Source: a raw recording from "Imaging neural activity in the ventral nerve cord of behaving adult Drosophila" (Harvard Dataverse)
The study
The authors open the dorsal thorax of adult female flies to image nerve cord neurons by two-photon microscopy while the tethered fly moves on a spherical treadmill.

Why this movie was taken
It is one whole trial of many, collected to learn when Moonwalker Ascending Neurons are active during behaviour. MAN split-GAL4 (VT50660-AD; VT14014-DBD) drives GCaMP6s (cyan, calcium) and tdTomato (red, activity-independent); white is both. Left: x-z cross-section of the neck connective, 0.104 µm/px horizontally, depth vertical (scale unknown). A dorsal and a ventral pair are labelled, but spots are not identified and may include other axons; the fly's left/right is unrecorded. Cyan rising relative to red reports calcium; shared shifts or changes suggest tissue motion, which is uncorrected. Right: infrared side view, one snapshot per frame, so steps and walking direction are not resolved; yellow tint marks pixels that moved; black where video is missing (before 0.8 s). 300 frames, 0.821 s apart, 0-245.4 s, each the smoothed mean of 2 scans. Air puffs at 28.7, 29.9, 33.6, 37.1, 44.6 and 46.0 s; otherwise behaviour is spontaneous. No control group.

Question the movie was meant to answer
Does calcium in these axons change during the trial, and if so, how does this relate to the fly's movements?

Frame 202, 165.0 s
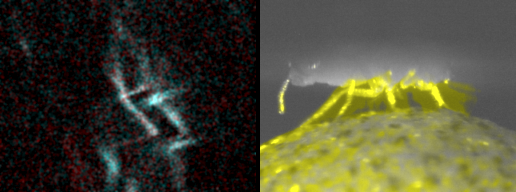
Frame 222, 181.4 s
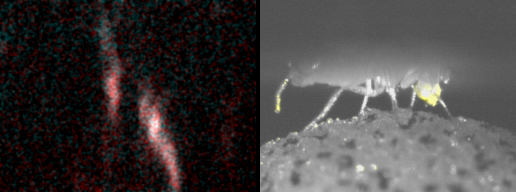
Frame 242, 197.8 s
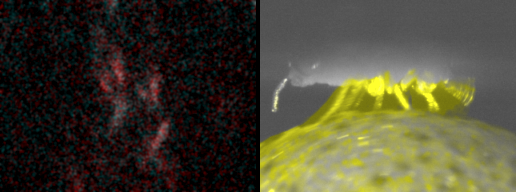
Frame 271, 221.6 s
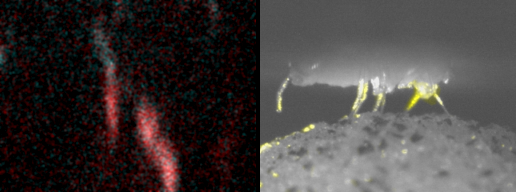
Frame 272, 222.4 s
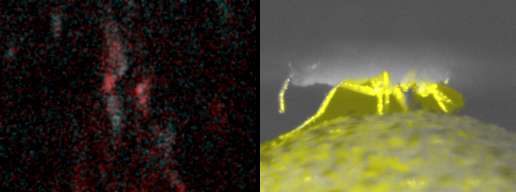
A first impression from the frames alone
The sharpest joint calcium steps coincide with legs drawn in and weakened ball motion, as if the axons report braking, pushing or a sudden posture change. Seen: at 174.8 and 224.1 s GCaMP6s dominates both axons while the ball moves less and the stance is compact; the notes describe the same at 164.1 s. The ball is still soon after two strong episodes (by 181.4 and 225.7 s) and after the weaker 194.5-195.3 s rise (by 197.0 s). Established: in other recordings these neurons were most active in backward walking and ball pushing (PMC10076225). Inference: the axons may signal an effortful or decelerating leg action that ends bouts, rather than walking itself. Against it: the rises at 86.2 and 129.7 s come in full movement, and stops at 67.3 and 244.6 s lack a clear rise. GCaMP6s lag also means the causal action may precede each step.

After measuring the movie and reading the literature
Neck-axon calcium jumps do not predict stopping
Calcium in two neck axons of a walking fly jumps sharply, and in two of the three strongest episodes the ball slows with the legs gathered, but over four recordings of three flies a jump was followed by a stop no more often than ordinary walking was (20 of 45 jumps, against 283 of 662 other moving moments).

Not tested: whether the fly was pushing, braking or stepping backward. The movie has one snapshot per 0.82 s and no ball direction, so cause is inferred. The braking idea needs stops or slowing to follow calcium onsets more often than ordinary walking; that test came out against it.

Moonwalker ascending neurons send axons from the nerve cord to the brain. The first reader saw that the sharpest calcium steps fell when the legs were drawn in and the ball slowed. The calcium steps at 164.2, 174.9 and 223.3-224.1 s are real: the ratio rises in both axons and decays over seconds without a matching red step. Red in single-axon boxes does fluctuate, because the tissue moves. The behavioural half holds in two of the three episodes. At 174.9 s the ball moves almost as usual (0.86, against a median of 0.90) and the stance is unremarkable. Frames that are both compact and slowed are rare, and three of five carry a step, more than circular shifts gave; but this was chosen afterwards and rests on two episodes.

Slowing does not generalise. In three movies of two other flies, 6 of 40 onsets fell in slowed frames, the same rate as other moving frames (70 of 469). Nor do onsets announce stops: over four movies 20 of 45 were followed by a still frame, against 283 of 662 other moving frames, and steps lay near 13 of 71 stops but in 70 of 317 windows inside walking. One fly 2 movie leans towards braking (6 of 21 stops, 4 of 36 windows), while the other leans away. Gathered hind legs recur at onsets in fly 5 (p = 0.003), but not in fly 2, and miss significance here (p = 0.058). Brief or mild slowing would escape, because the motion tint saturates and is pooled over each frame.

The pushing reading is the source paper's own: dorsal-axon events go with rapid back-and-forth ball rotation as flies extend all six legs to push down. A later survey agrees on pushing and backward walking. Separate "Brake" ascending neurons are active in ball-pushing and grooming, so a pushing-braking link exists for another cell type.

I conclude, for these three flies only, that the steps do not mark braking or stopping in general, and that pushing, as published, is the likeliest cause. What is left as new is small: a hint that some onsets come with gathered hind legs, which full-rate leg tracking and signed ball rotation could test.

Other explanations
1. Brief backward steps (about 20%). For: published encoding. Untested: ball direction is unresolved.
2. Braking or bout-ending signal (about 8%). For: at 222.5-225.0 s the ball goes 0.88->0.61->0.26->0.00 as the ratio climbs; one fly 2 movie (1814) leans this way, with steps near 6 of 21 stops against 4 of 36 in-walk windows, and a median ratio rise at stops of 0.44 against 0.17, p = 0.17. Against: pooled over four movies, steps lie near 13 of 71 stops and in 70 of 317 in-walk windows; 20 of 45 onsets precede a still frame, against 283 of 662 other moving frames; the fall in ball motion after onset is no larger than for other moving frames in any movie (p = 0.34-0.86).
3. Tissue motion or focus as the whole cause (about 3%). For: axons are smeared and doubled within frames and box red fluctuates. Against: whole-field red has no matching step and the ratio decays over seconds.
4. Chance pairing of two selected episodes with slowing (compatible with the best explanation). For: post hoc test; no repeat of slowing in 3 movies.
The remaining few percent is other movements, such as grooming or struggling, not scored here.

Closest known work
Nearest: PMC6197219 (source; opened, passages). Same line, preparation and pushing account. Differs: legs described as extended; no stop analysis in the passages read. Left as new: only an unproven hint that hind legs are gathered at some onsets, and a small negative result on stopping.
PMC10076225 (opened, passages): these neurons encode pushing and backward walking, forward walking more weakly. Differs: regression and behaviour averages, not stops after onsets.
PMC11446846 (opened, passages): different ascending "Brake" neurons raise leg-joint resistance and halt the fly; their activity correlates with ball-pushing or grooming, in a subset of halts. Different cell type.
PMC7710706, PMC7605633, PMC8298091 (not opened; search openings only): backward-locomotion circuits.

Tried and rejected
Ball-texture sharpness as a speed measure failed its check (moving median 4.8, still 4.7). Moving frames: ratio change against ball fraction, stance width and hind edge in the same frame, p = 0.50, 0.72, 0.88. Stop-aligned rise, at stops against in-walk: main 0.04/0.06, p = 0.35; 1814 0.44/0.17, p = 0.17; 1806 0.17/0.12, p = 0.68; 1801 0.39/0.52, p = 0.043, opposite to braking. That ratio mixed dorsal and ventral spots in the other movies, so onsets were redone with a dorsal crop. Conjunction with step in other movies: p = 0.10, 0.32, 1.0.
Withdrawn from my first draft: that most jumps "do not end" movement. About half of the onsets in other movies are followed by a still frame; the point is that this is no more than chance.
Could processing produce it? Each imaging frame is a smoothed mean of 2 scans in a moving x-z section: this can smear axons and blur which came first within about a frame, but not a multi-second ratio rise in both axons. I undid the display gamma. The tint pools a whole frame and saturates near 0.9, so mild or brief slowing is missed; stance comes from one snapshot per frame and can miss or pick a moment by chance.

